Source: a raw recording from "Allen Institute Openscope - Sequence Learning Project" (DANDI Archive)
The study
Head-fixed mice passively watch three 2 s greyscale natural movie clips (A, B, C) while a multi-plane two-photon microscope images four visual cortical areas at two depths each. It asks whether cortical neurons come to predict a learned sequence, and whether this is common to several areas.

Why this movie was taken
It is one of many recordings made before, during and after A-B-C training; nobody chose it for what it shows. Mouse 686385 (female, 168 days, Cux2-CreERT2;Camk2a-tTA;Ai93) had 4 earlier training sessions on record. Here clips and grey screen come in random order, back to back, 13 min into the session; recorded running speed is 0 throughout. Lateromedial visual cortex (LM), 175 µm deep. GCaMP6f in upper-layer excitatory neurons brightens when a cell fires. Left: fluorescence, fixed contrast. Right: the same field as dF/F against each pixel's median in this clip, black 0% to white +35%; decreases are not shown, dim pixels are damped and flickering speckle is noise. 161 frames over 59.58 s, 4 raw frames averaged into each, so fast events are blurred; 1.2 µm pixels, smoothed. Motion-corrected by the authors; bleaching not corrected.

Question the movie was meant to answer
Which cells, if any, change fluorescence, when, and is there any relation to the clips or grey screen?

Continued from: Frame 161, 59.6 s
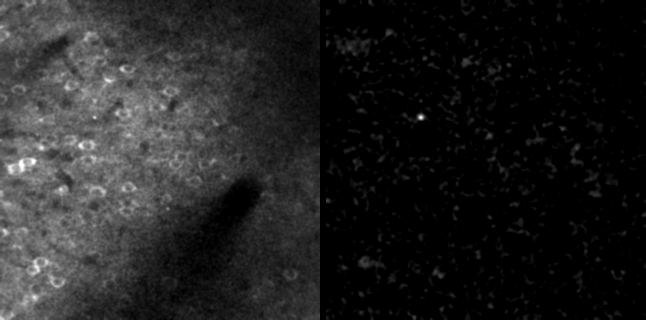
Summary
Upper-layer excitatory neurons of LM report spiking through calcium entry that brightens cytoplasmic GCaMP6f, then fades as calcium is cleared. Over the minute the population fired sparsely: in about nine of ten samples zero to two somata were clearly raised in dF/F. The active cells changed within about a second, but not at random. Two neurons in the dim tissue beyond the shadow fired within about 0.5 s of all nine C onsets, usually with a third, slightly later cell at the field edge (for example 13.0-13.4, 25.3, 39.1-39.5 and 57.3 s). A neuron with bright dendrites fired within about 0.4 s of eight of ten A onsets (3.0, 21.2, 31.3 and 59.2 s among them) and in no other period. B brought a broader mix of cells with a diffuse rise, largest at 19.4 s. Strong bursts filled a soma and its processes at 21.2 and 34.3 s. Grey screen was usually near silent, as before 25.3 s, with occasional single cells.

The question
Read against the recorded stimulus times, the movie answers this clearly for some cells. The two C neurons each rose in 9 of 9 C presentations, and in none and one of the 21 other periods. The third C cell rose in all nine too, but more weakly in some. The A neuron rose in 8 of 10 A presentations and none of 20 others. Other cells follow later parts of a clip: one at the field edge rose 1.2-1.6 s into four of five B clips, and a ring-shaped cell about 0.5-0.8 s into several A clips. With five to ten repeats these weaker preferences are provisional, and many cells fired only once or twice. Running was zero throughout, so locomotion does not explain the pattern. The tissue moved visibly only at the start and near 53.2 s. The C pair answered whether C followed A, B, C or grey, so no dependence on the trained order is visible, and one minute after training cannot show learning or prediction.

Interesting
1. A few very reliable cells carry clip identity in a mostly silent field. In a training recording from the same mouse a week earlier, two neurons at matching positions also fired to C, strongly in about half of ten presentations and not to A or B. They may be the same cells, stable for a week and perhaps more reliable now. Confident in the selectivity, moderately sure of the cell match, unsure of the change. Test: register the cells across all sessions and count responses per clip.

2. C neurons sometimes fired again just as grey replaced C (27.2 and, weakly, 41.0 s). This could be an offset response, or activity at the time the trained next clip was missing; in V1, activity rises when an expected stimulus is omitted, but not when another replaces it (PMC10849505). Only two such changes occurred, so low confidence. Test: compare all C-to-grey changes before and after training, and with A-to-grey and B-to-grey.

3. Resting brightness and firing are poorly matched. The brightest pair of somata never rose more than about 10%, while the C neurons were hard to see unless active. The pair may hold more indicator or have higher resting calcium, which would hide small events. Moderately sure of the mismatch, unsure of the cause. Test: targeted electrical recording, or a calcium-insensitive co-expressed marker.

